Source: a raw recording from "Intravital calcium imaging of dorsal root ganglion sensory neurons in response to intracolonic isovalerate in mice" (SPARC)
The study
The authors expose the L6 dorsal root ganglion of isoflurane-anaesthetised NaV1.8-GCaMP6s mice (10-30 weeks), stabilise the spine and image the ganglion by confocal microscopy while isovalerate (200 μM) is given into the colon through a rectal catheter. A separate group gets alosetron, a 5-HT3 receptor antagonist, 10 minutes before isovalerate, to test for serotonergic signalling.

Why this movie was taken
It is one of many recordings from 16 females and 22 males, and belongs to the alosetron plus isovalerate group. Grey is GCaMP6s in NaV1.8 neurons (brighter when calcium rises). One panel, 497 frames over about 1007 s, about 2 s apart (the record's general description says 1 frame per second); 1.66 µm per pixel, field about 850 µm wide. Lightly smoothed, gamma 0.7, one contrast for the whole movie; movement is not corrected, so shifts in position or focus can change brightness. When the enema is given, and which protocol step this file covers, is not recorded. The recording was not chosen for what it shows and may be uneventful.

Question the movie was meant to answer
Does the calcium signal of neurons in this ganglion change during the recording, and if so in which cells and when?

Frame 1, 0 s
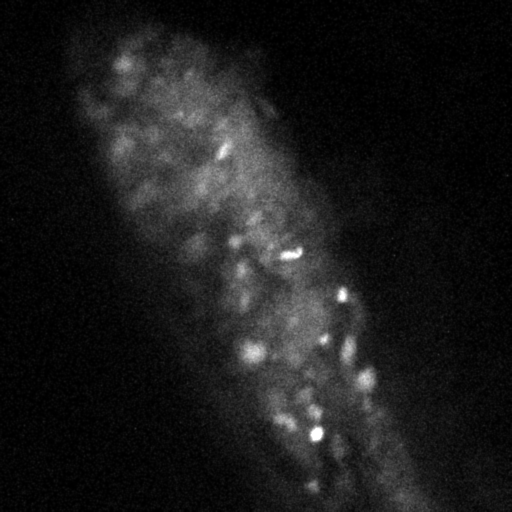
This is the L6 dorsal root ganglion, a cluster of sensory cell bodies whose axons run out to pelvic targets, including the colon, and centrally into the spinal cord. The NaV1.8 neurons, mostly nociceptors, carry GCaMP6s. When spikes arrive, voltage-gated channels admit calcium into the soma and the sensor brightens within a second or so, then fades over seconds. Isovalerate, a bacterial short-chain fatty acid, is known from other work to make enterochromaffin cells release serotonin, which excites colonic afferent endings through 5-HT3 receptors. Alosetron blocks those receptors, so a serotonergic response should shrink in this animal; only a minority of L6 neurons supply the colon in any case.

At this moment most neurons look quiet: dim, blurred somata merge into a haze from labelled cells and fibres out of focus, while the tapering end probably leads into nerve or root. A few rounded cells, roughly 20-40 µm across, stand out near that end. They may have high resting calcium, strong sensor expression or simply better focus; one frame cannot separate these. The brightest short, rod-like or bent bodies are less soma-like, and could be axon segments or autofluorescent non-neuronal cells. Only a transient rise would show firing.

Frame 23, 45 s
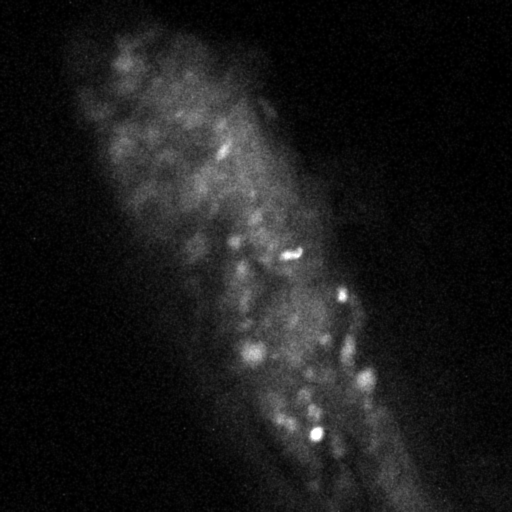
A few small neurons are already active: their calcium rises and falls within these 45 s while their neighbours stay constant. The small soma just beyond the left large soma more than doubles its signal at about 10 s, sinks back within some 8 s, then rises again at 30 s and is still raised at 45 s. The small cell beside the brightest compact body near the tapering end starts high, drops by 10 s and makes a second rise that peaks near 40 s. A cell at the far tip of the ganglion falls from a high start to under half.

Each body brightens in place, keeping its outline, and the adjoining large soma does not follow. Movement through the focal plane should alter neighbours together, so calcium transients, probably from short runs of spikes, are the better reading. The two large somata and the rod-like bodies hold nearly steady, fitting resting calcium, strong label or autofluorescence, while the compact body between the large somata fades smoothly, perhaps by bleaching. With the enema time unknown, this activity may simply be ongoing background firing.

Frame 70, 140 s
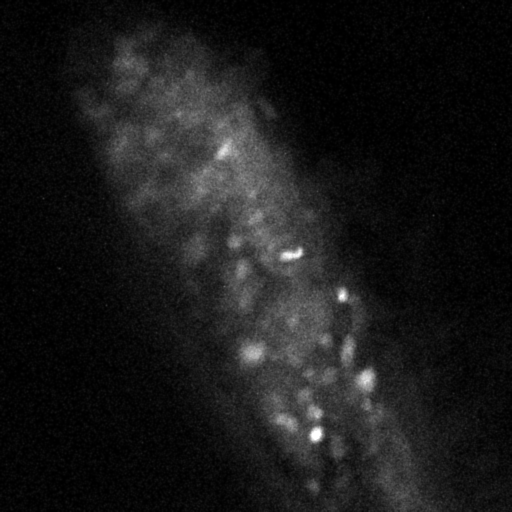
Several small neurons keep producing separate calcium transients, each at its own pace. The cell at the far tip pulses at about 62, 97 and 133 s, a rhythm near 35 s. The cell beside the brightest compact body doubles its signal at about 85 s, returns to its low level by 100 s and climbs again from about 133 s. The small soma beyond the left large soma is raised at 73-85 s and 99-119 s. Of the pair between the large somata, the member nearer the right one brightens abruptly at about 107 s and stays raised at 140 s.

These timings do not line up, so the cells are not driven as a group and are not all being moved by one shift of the tissue. Repeated spike bursts are the likely source, though calcium release from internal stores could contribute. The two large somata keep their signal. A bright patch at the broad end fades gradually, without any pulse, which fits bleaching or slowly falling calcium. Nothing here separates ongoing activity from a response to the colon.

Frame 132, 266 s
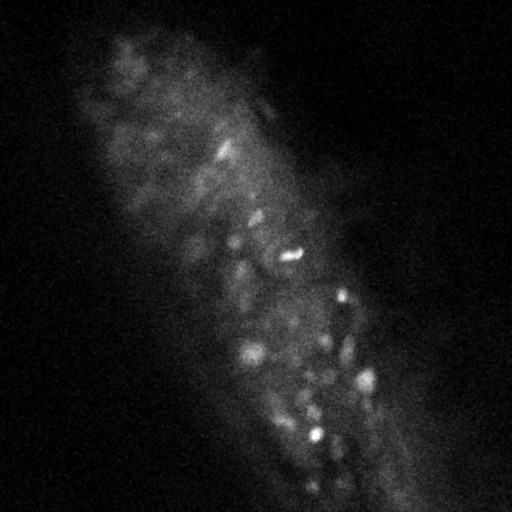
The same scattered small neurons stay active, and some now hold their calcium high for longer. The small soma beyond the left large soma remains raised from about 158 to 207 s, then gives a shorter event at 239-249 s. The cell beside the brightest compact body is raised for most of the time between 140 and 257 s, and its dimmer look at 266 s is only a brief trough. The far-tip cell keeps pulsing, at about 172, 219 and 267 s, and the pair member nearer the right large soma has new rises near 196 and 259 s. A second cell near the tip gives its first clear event at 255 s.

Plateaus of tens of seconds suggest sustained or repeated firing, since a single short burst should fade sooner. The events remain unaligned between cells. One other change is slower: a small body between the broad end and the bent rod gains about a quarter between 150 and 227 s without decaying. That could be slow calcium gain or a change in depth. The two large somata barely change, and no active cell can be identified as a colonic afferent.

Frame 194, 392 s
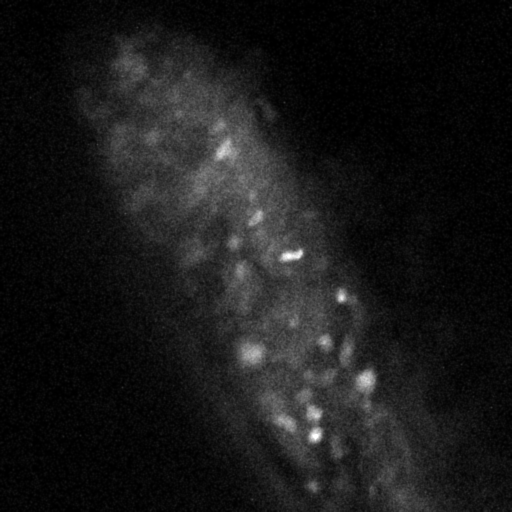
Small neurons continue to fire off separate calcium transients, and new ones join in. A cell beside the tapering end, lost in haze until now, brightens to more than twice its level at about 326 s and fades over some 20 s. The second cell near the tip gives two clear events, near 320 and 385 s. The small soma beyond the left large soma is raised from about 267 to 310 s and again in three shorter episodes between 339 and 385 s. The cell beside the brightest compact body flashes at 276 s, dips, and is then raised for most of 304-392 s, so its recovery is renewed activity.

Both members of the central pair brighten near 341-353 s, but across the interval the cells keep different rhythms and no common wave crosses the ganglion. At the broad end, a small body beside the bright rod brightens slowly over the last minute or two. The two large somata change by only a few per cent, arguing against a general rise in excitability. These cells are probably firing in repeated runs, but what drives them is not shown.

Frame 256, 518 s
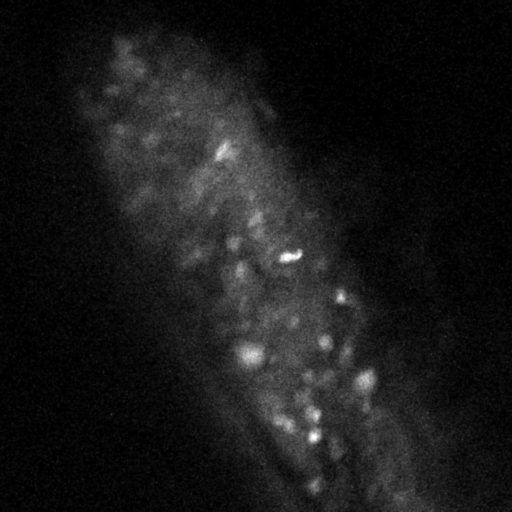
More small neurons become active toward the end of this interval. From about 500 s, a soma next to the small body between the broad end and the bent rod gives its first clear event. A cell at the outer edge of the broad end switches to a raised level at 509 s, and a dim cell beside the bent rod brightens briefly at 505 s. Beside the broad-end rod, one soma begins a series of short transients of about 7 s, while its neighbour swells slowly to a maximum near 420-440 s and then fades.

Cells active earlier go on: the small soma beyond the left large soma is raised at 395-420 s and for most of 434-518 s, and the cell beside the brightest compact body is up almost throughout after 434 s. The far-tip cell stops pulsing and stays raised, perhaps firing more continuously. The cluster of onsets could be shared input, but it is no tighter than independent rhythms could produce, and tissue movement may also have exposed new cells. The left large soma gains about 14% while the right loses about 13%, slow opposite changes that fit a small depth shift.

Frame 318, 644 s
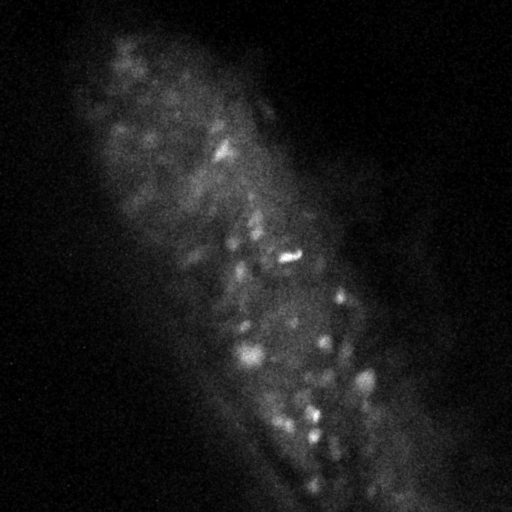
This interval holds the strongest calcium transients so far. The soma that first became active near 500 s, beside the small body between the broad end and the bent rod, fires again at about 531 s, then climbs to nearly three times its resting signal at 592 s and returns within about 20 s; a further rise is under way at 644 s. Its outline stays fixed and the adjoining body hardly changes, as expected for calcium in one cell. A cell beside the bent rod nearly doubles for only about 7 s at 631 s.

The small soma beyond the left large soma is raised at 531-556, 574-607 and from 627 s. These periods overlap those of the stronger cell, but no more than two independent rhythms might. The cell beside the brightest compact body dips at 578-588 s and then reaches its highest level near 639 s, while the outer broad-end cell falls quiet after 576 s and the soma beside the broad-end rod keeps up its brief transients. The left large soma is steady; the right continues its slow decline. Individual neurons are clearly active, but no response to isovalerate or block by alosetron can be inferred.

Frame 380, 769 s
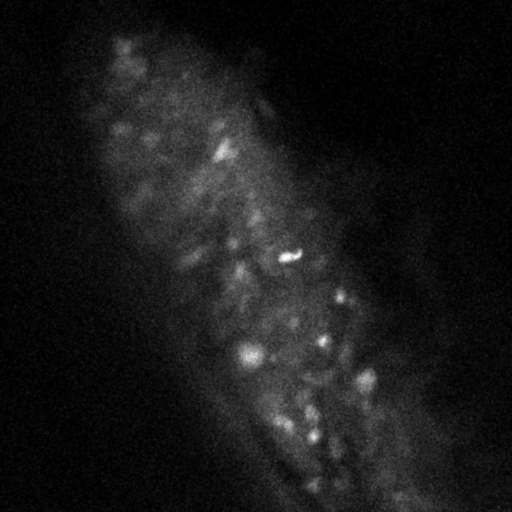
Activity passes from some small neurons to others. The cell beside the brightest compact body ends its long raised period at about 680 s, returns briefly near 696 s and stays low after about 720 s. Its compact partner, which does not pulse, fades slowly. The strong soma between the broad end and the bent rod has its last event here at about 649 s and is then silent, and the second tip cell stops after an event at 696 s.

Others remain busy. The soma beside the broad-end rod fires brief transients at about 672, 714, 739 and 763 s. The small soma beyond the left large soma is raised until 684 s and from 702 to 761 s, switching on within a few seconds while the large soma next to it stays constant. The compact body between the large somata, which had been fading or gaining only slowly, develops fluctuations with a sharp peak at 745 s. The pair beneath it looks crescent-like at 769 s because its right member is between two rises, leaving the fainter partner. The separate endings argue for cell-specific activity rather than a ganglion-wide quieting. The left large soma is steady and the right still declines.

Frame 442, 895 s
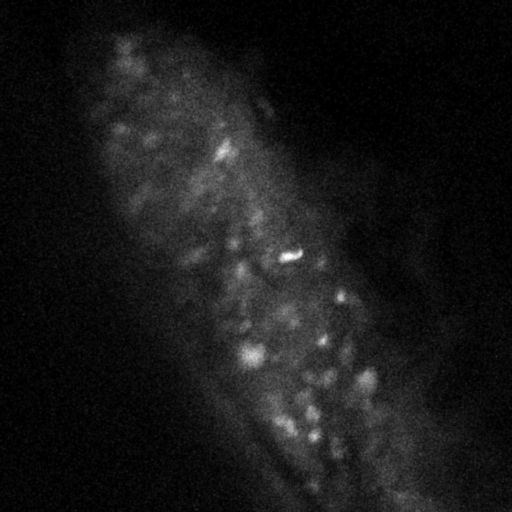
Small neurons keep firing separately, and a further one joins. One lobe of the elongated pair near the tapering end, previously almost constant, climbs from about 800 s, peaks at 860-877 s at well over one and a half times its earlier level, and is falling by 895 s. Its adjoining lobe stays unchanged, so the rise belongs to one cell rather than to better focus on both.

Between the large somata, the pair seems to change from a crescent to two round cells because its right member turns on repeatedly, at about 777-797, 808-848 and from 864 s; the drop near 853 s is a gap between events. The outer broad-end cell is raised again from 803 to 893 s, and a diffuse cell near the compact central body from 848 s. The compact body itself loses brightness overall, with small peaks near 852 and 877 s. The small soma beyond the left large soma is raised at 795-852 s and only briefly afterwards, while the soma beside the broad-end rod continues its short transients. The left large soma holds steady and the right one loses about a tenth. The activity is real but scattered, and its link to the colon remains unknown.

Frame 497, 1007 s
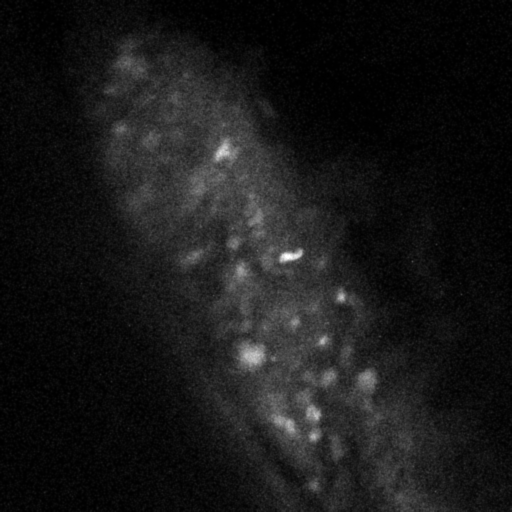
Small neurons are still active when the recording ends. The pair member nearer the right large soma falls quiet after about 927 s, gives one short event near 980 s, then roughly doubles between 997 and 1007 s; its partner stays faint, and the movie stops before that last rise can decay. The small soma beyond the left large soma is raised from 911 to 982 s, its longest late episode, and is low from about 985 s until it begins to rise at the final moment. The soma beside the broad-end rod fires at about 901, 946, 976 and 1000 s, the last being its largest transient.

Two cells repeat earlier events: the one beside the bent rod nearly doubles at 962 s, and the one beside the tapering end, active once at 326 s, brightens again at 968 s for some 13 s. A diffuse cell near the compact central body drops back at about 946 s. The left large soma is stable and the right loses a further sixth or so.

The ganglion thus shows continuing, uncoordinated calcium activity in scattered small neurons. Without enema timing or an untreated comparison, neither a response to isovalerate nor a block by alosetron can be read from it.

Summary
NaV1.8 sensory neurons in the L6 ganglion carry signals from pelvic organs to the spinal cord; spikes admit calcium into the soma, where GCaMP6s brightens and then fades. Between 0 and 1007 s, about 20 small cells, several measuring roughly 20-25 µm across, made calcium transients, most of them repeatedly. Events usually lasted about 8 to 60 s, and each cell had its own rhythm. One soma beside the broad-end rod gave brief 7 s transients, while the small soma beyond the left large soma stayed raised for up to about 70 s at a time.

The bodies brightened in place while their neighbours held steady, and their timing did not follow the ganglion's slow drift of a few micrometres, so calcium explains these events better than focus. Slower changes are less certain: the right large soma lost about half its signal, mostly after 400 s, while the left dipped, recovered and ended near its starting level.

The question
Yes: calcium changes in individual small neurons, from the first seconds to the last frame. The cells beyond the left large soma, beside the brightest compact body, at the far tip and in the central pair are active early. Others join later: a soma between the broad end and the bent rod from about 500 to 660 s, with its largest peak at 592 s, and cells beside the two rods mostly after 480 s. Among the cells followed, about 6-11 were active in each 100 s before 500 s and 11-14 afterwards. Onsets coincided no more than chance would allow, so there is no ganglion-wide wave. The later increase could be input from the colon, changing excitability or cells drifting into view. Two isovalerate-only recordings and another from the alosetron group also contain repeated transients in scattered cells, so such activity does not by itself mark a drug effect. Without enema timing, neither isovalerate's effect nor alosetron's block can be judged.

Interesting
1. Some small neurons alternate between raised and low calcium for the whole recording. They probably fire spontaneously in runs, but spikes were not recorded and internal calcium stores may contribute. Spontaneous activity was also found by GCaMP6s imaging in about 8% of L4 neurons of saline-treated control mice, and lidocaine on the nerve silenced such firing in inflamed animals (PMC11017743). A nerve block here would show whether the drive comes from the periphery. I am confident of the transients, less so of their cause.

2. The neurons that become active near 500 s are the best candidates for a stimulus response, but with low confidence. Colorectal neurons make up less than 10% of L6 neurons (PMC6513768), and none is identified here. A retrograde tracer from the colon, a logged enema time and a vehicle enema would test this.

3. The brightest stable bodies do not behave alike. The bent rod keeps its signal within about a tenth while the surrounding haze fades by about a third, which fits a source other than the sensor, such as autofluorescence. The elongated body beside the right large soma falls smoothly to a third from the start, and the brightest compact body also fades, by more than half. Bleaching, falling calcium or depth drift could cause this. A calcium-independent red label, z-stacks and a lower-laser-power control would separate them.

